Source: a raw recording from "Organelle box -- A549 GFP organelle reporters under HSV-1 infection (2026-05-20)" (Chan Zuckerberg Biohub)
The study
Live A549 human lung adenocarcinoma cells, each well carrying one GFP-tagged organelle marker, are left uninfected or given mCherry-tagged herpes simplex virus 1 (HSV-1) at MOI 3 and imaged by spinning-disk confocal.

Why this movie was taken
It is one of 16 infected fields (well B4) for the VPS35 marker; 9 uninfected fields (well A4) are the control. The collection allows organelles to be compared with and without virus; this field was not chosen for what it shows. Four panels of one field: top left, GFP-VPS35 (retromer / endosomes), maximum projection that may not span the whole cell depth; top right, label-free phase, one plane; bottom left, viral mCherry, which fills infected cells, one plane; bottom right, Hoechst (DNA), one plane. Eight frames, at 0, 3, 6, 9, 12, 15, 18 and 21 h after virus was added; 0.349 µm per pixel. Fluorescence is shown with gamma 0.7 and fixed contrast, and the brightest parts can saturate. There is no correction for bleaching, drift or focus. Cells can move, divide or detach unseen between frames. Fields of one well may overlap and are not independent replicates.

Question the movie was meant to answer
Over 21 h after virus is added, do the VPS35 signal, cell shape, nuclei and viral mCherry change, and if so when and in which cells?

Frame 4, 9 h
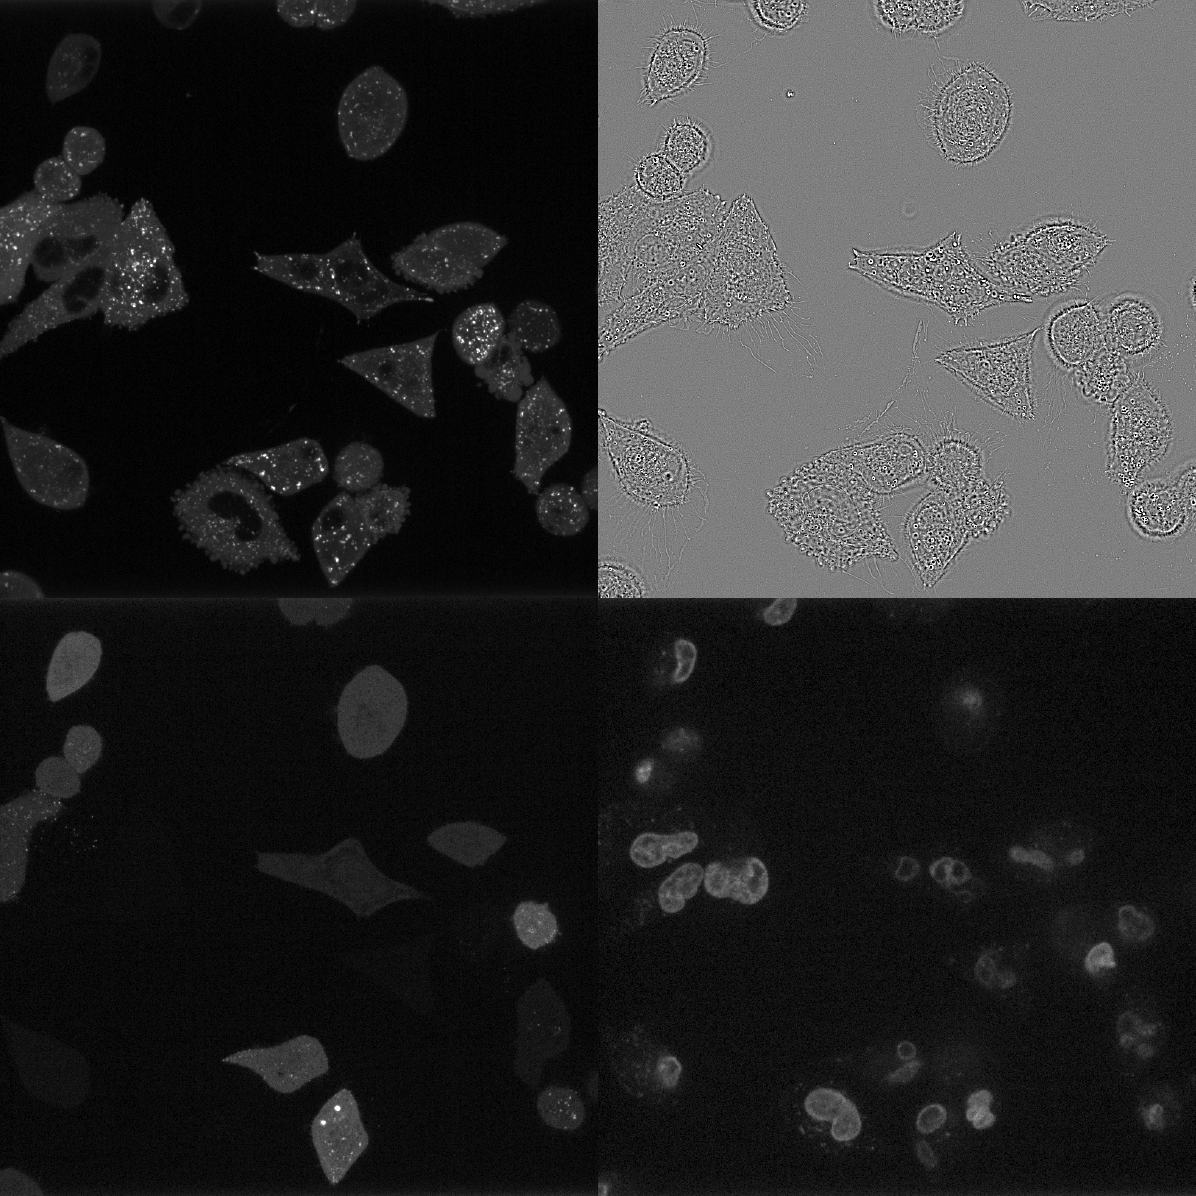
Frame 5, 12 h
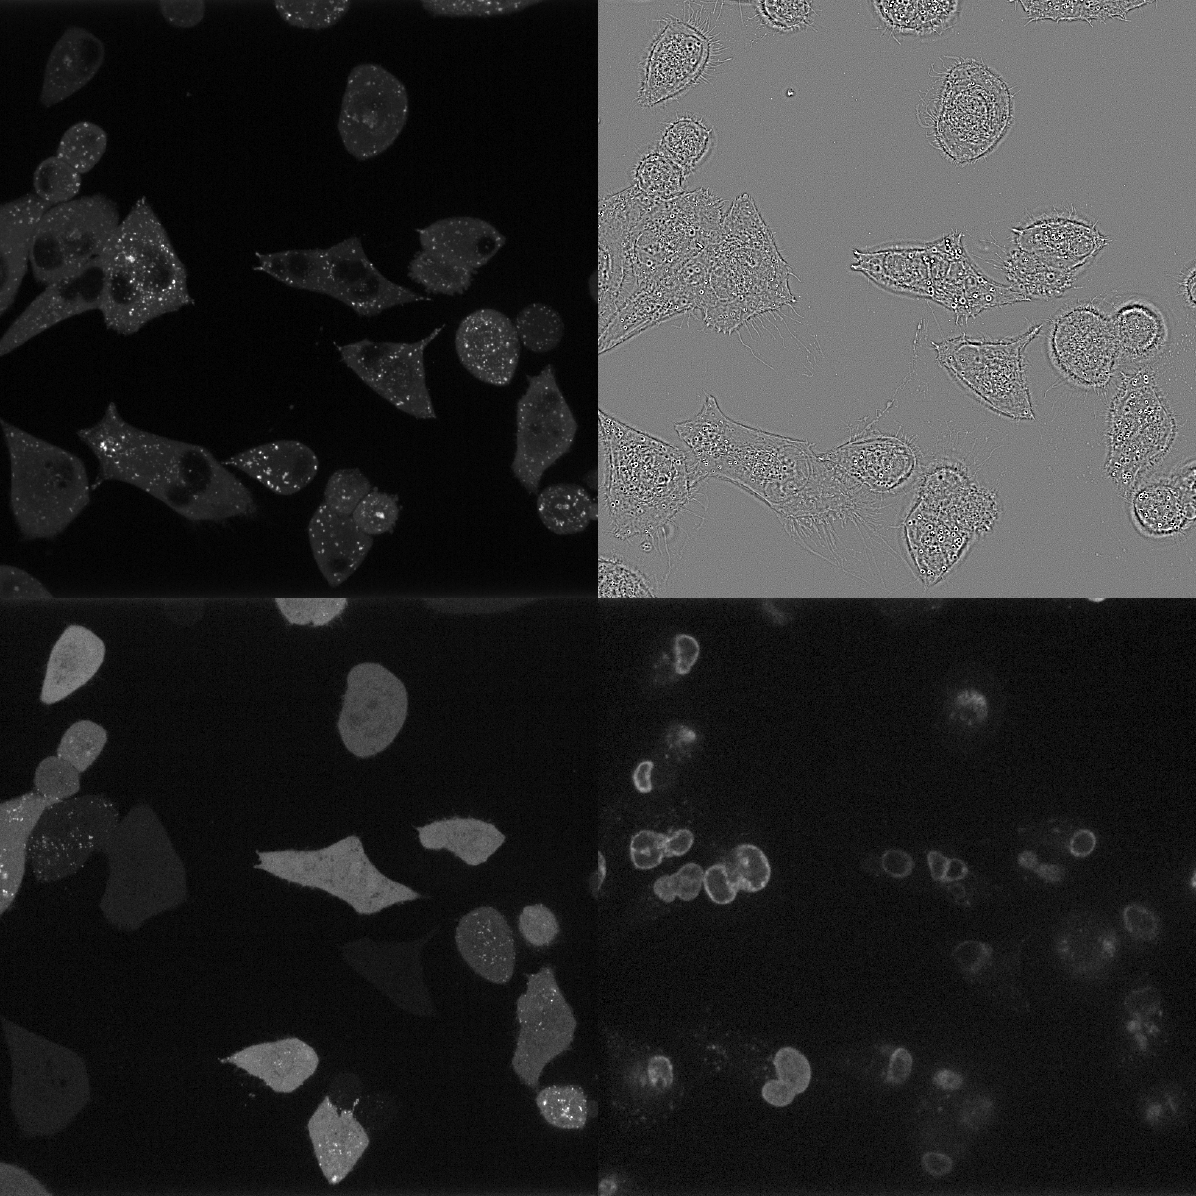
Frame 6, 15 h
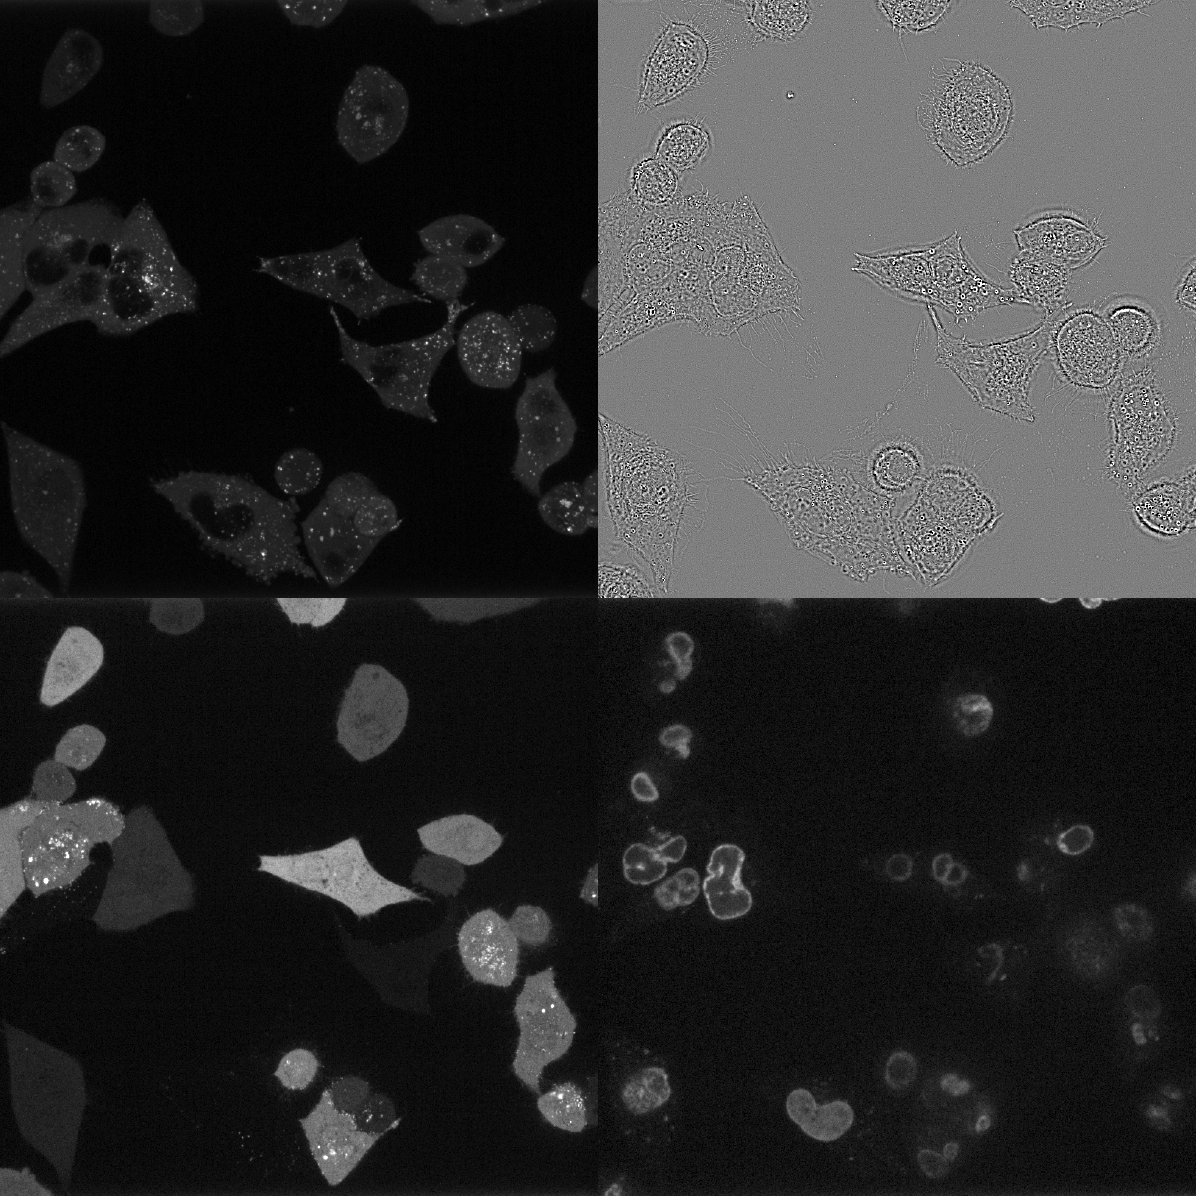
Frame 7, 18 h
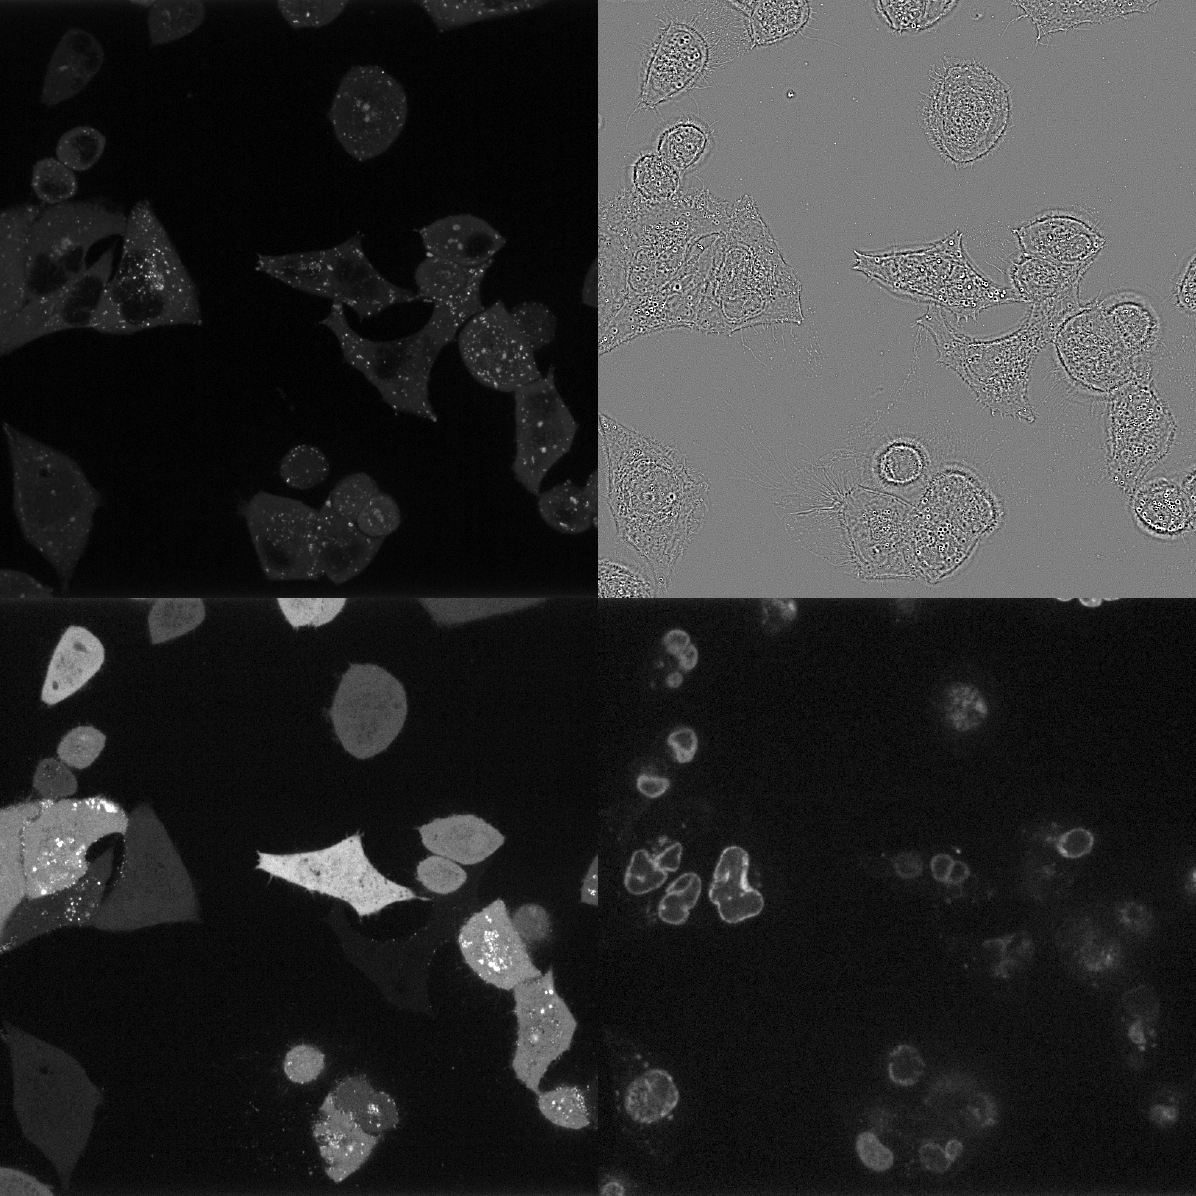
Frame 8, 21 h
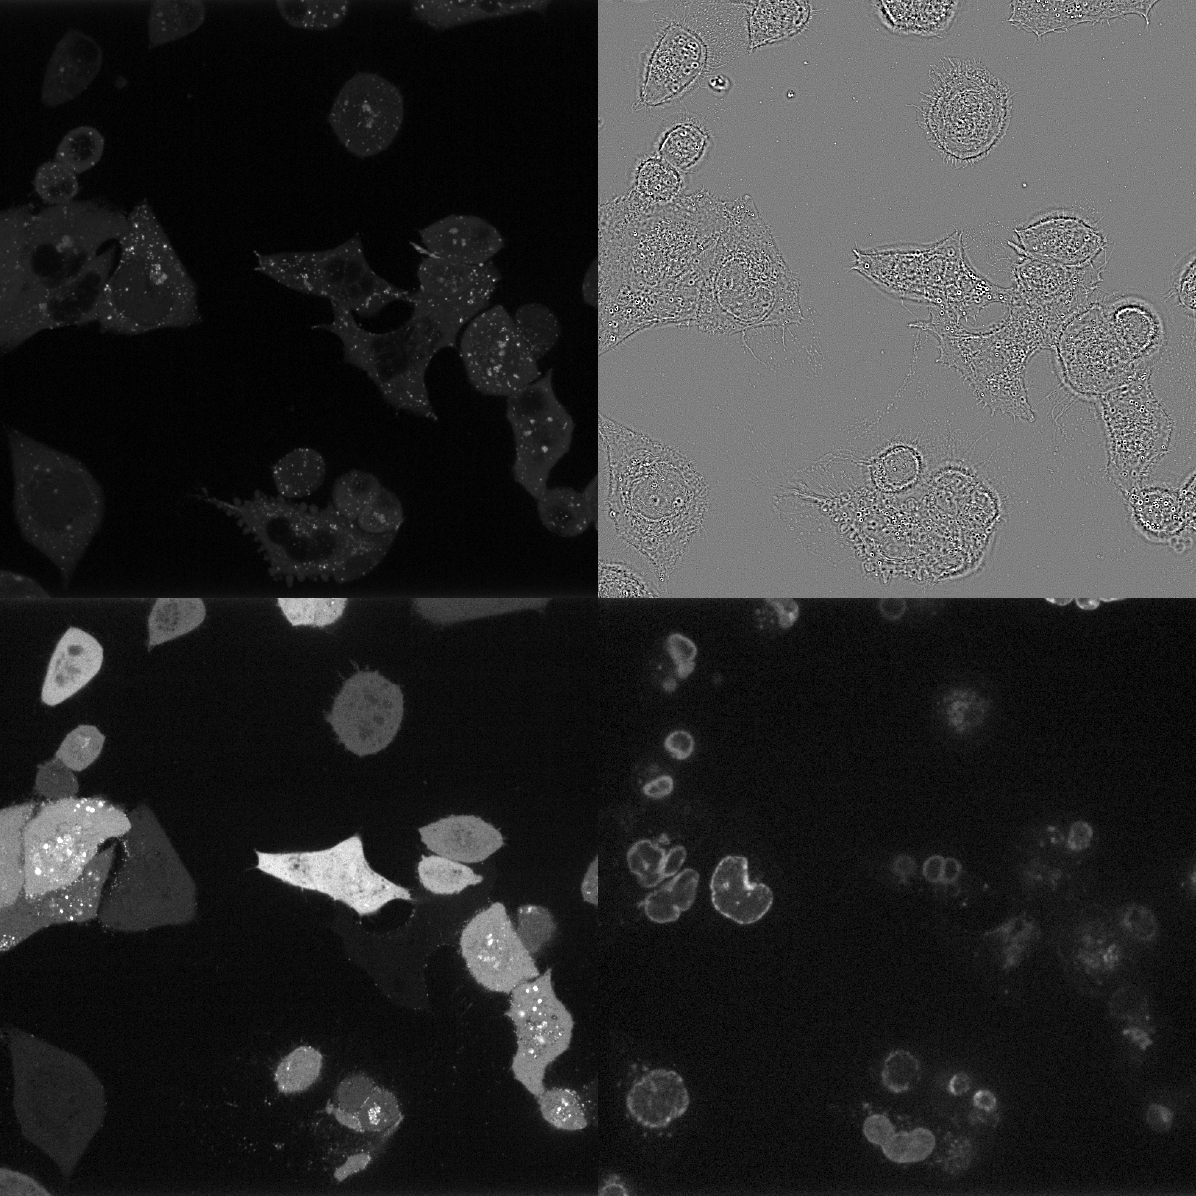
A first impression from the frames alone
Bright mCherry specks appear before diffuse viral expression in a cell touching an infected neighbour. Frames: the middle cell has scattered mCherry specks at 9 h without a diffuse signal. It gains haze by 12 h and strong diffuse signal with larger specks by 15 h. The lower member shows specks with only a trace of haze at 15 h and then brightens. Inference: the specks may be infected-cell material or virus clusters passed from the neighbour, so they could mark the inoculum of a secondary infection. Early reporter protein delivered to lysosomes is the main alternative, since mCherry resists lysosomal degradation.

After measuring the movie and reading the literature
Red viral dots precede red haze in cells
In one clear and one borderline cell of a herpes-infected field, small red dots appear before the usual even red glow; later dots lie mostly over the cell's own nucleus, and the images cannot show whether the first ones came from the infected neighbour.

What cannot be tested comes first: the tag is not named, mCherry and Hoechst are single planes, and frames are 3 h apart. Cause therefore stays open.

The order the first reader described is seen in one cell and nearly in another, of about 21 positive nuclei in the field. The middle cell has no specks at 6 h and 14 at 9 h, when its remaining signal (10.20 grey) equals that of its negative neighbour (10.16). Haze follows (30 at 12 h, 100 at 15 h). The lower cell has 13 specks with a trace of haze at 15 h. The right-hand cell of the same group did the reverse. Other fields of the well add one clear and one weak case in three. Uninfected fields have at most 2 specks per frame.

The reader did not place the specks. At 12 and 15 h in the middle cell, 19 of 28 and 19 of 25 lie over the nucleus, more than chance even when matched for distance to the cell edge (p=0.0015 and 0.001); VPS35 puncta show no such excess. But at 9 h, the frame that matters, it is 9 of 14, and p falls from 0.04 to 0.095 once edge-matched; a 2-3 pixel shift of the mask also moves it between 0.01 and 0.10. The 9 h specks show no bias to the infected neighbour (p=0.38) but lie near the nuclear rim (p=0.018), which suits both nuclear foci and incoming capsids. In another field one cell with nothing bright within 63 µm at 9 h had 51 specks at 12 h, 43 nuclear, though it was also diffuse by then.

I put foci from the cell's own infection at about 45% and material from the neighbour at about 33%. Against the second, added virus left no visible specks at 0 to 3 h. For it, late specks on the right-hand cell gather on the side facing bright cells (8.9 against 16.1 µm), in one already infected cell. Lysosomal reporter (13%) is untested.

Could the data processing create this? Not the specks: mCherry is a single unprojected slice, without averaging, and controls are clean. Gamma and fixed contrast do not create a speck, but uneven background of about 1 grey could hide a very faint haze, and a single slice could miss haze or specks elsewhere in depth. GFP is a projection, so its lack of overlap is weak evidence.

Particle transfer before recipient expression (PMC10883806) and nuclear flecks with spread to a neighbour's nucleus (PMC3432071) are in print. What is left is the order in a few A549 cells: modest interest.

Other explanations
(1) Virus or particle clusters from the infected neighbour, the first reader's inoculum: about 33%. For: contact; 9 h fits first progeny; 9 h specks are nearer the nuclear rim than chance (2.1 v 3.6 µm, p=0.018; not edge-matched), as incoming capsids would be; lower-cell specks nearer the neighbour (p=0.02, confounded); in the right-hand cell late specks gather on the side facing bright cells (10.0 v 19.2 µm at 18 h, n=6, p=0.002; 8.9 v 16.1 µm at 21 h, n=12, p<0.001), in 1 cell, already infected; extracellular specks go from 0 at 0-9 h to 43 at 21 h. Against: no neighbour bias in the middle cell at 9 h; the added virus left no visible specks at 0-3 h, so single particles are probably not detectable; extracellular specks are absent at 9 h and dimmer (about 200 v 306, threshold-limited). 
(2) Early mCherry in lysosomes: about 13%. For: perinuclear position, cytoplasmic specks, growth. Against: no prior haze, later nuclear excess. Untested: VPS35 is not a lysosome marker. 
(3) Overlying process of the edge cell: about 6%. No diffuse signal around the specks; no z-stack to exclude it. 
(4) Noise, autofluorescence or bleed-through: about 3%. Absent in controls and at 0-6 h in this cell.

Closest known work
Nearest: PMC10883806 (opened): live HSV-1 with gM-pHluorin and mRFP-VP26; a bolus of particles passes to an uninfected cell at about 14 h and mRFP-VP26 appears in its nucleus about 4 h later. Same: particles on a recipient before its own reporter. Differs: known tags, minute sampling, transfer seen; here transfer is unseen. 
PMC3432071 (opened): tagged VP26 gives small nuclear flecks and aggregates; particles also spread to neighbouring cells and reach the neighbouring nucleus (Fig. 3Ei by caption and text). Same: both nuclear foci and incoming particles. Differs: cells, mostly fixed, known tag. 
PMC6570482 (opened): single-cell HSV-1 imaging; new-infection peaks at 8 and 11 h put down to probable secondary infection. Same timing; specks not in the passages read. 
PMC11369692, PMC12716837, PMC2913958: search result only, not opened. 
Left as new: only the order in a few A549 cells with this unnamed tag.

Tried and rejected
Whole-frame count of specks in mCherry-negative cells misassigns areas near bright cells; hand-drawn outlines used instead. The frame 3 outline cuts the middle nucleus; used only for a count of zero. Hoechst/GFP registration gave a 2-3 pixel offset, so the nuclear test was repeated with shifted masks and an edge-matched null, which weakened the 9 h result. A combined p of 0.0045 for the first specks of the two cells is dropped: it rests on the unmatched null. Nuclear core test (more than 1 µm inside): 9 h p=0.06, 12 h 0.002, 15 h 0.12; lower 15 h 0.004, 18 h 0.06, so mixed. The per-nucleus census merges touching nuclei and has edge false positives. A failed script gave nothing. No contact statistic over all cells: too few speck-first cells. A search on transfer to bystanders found nothing close.

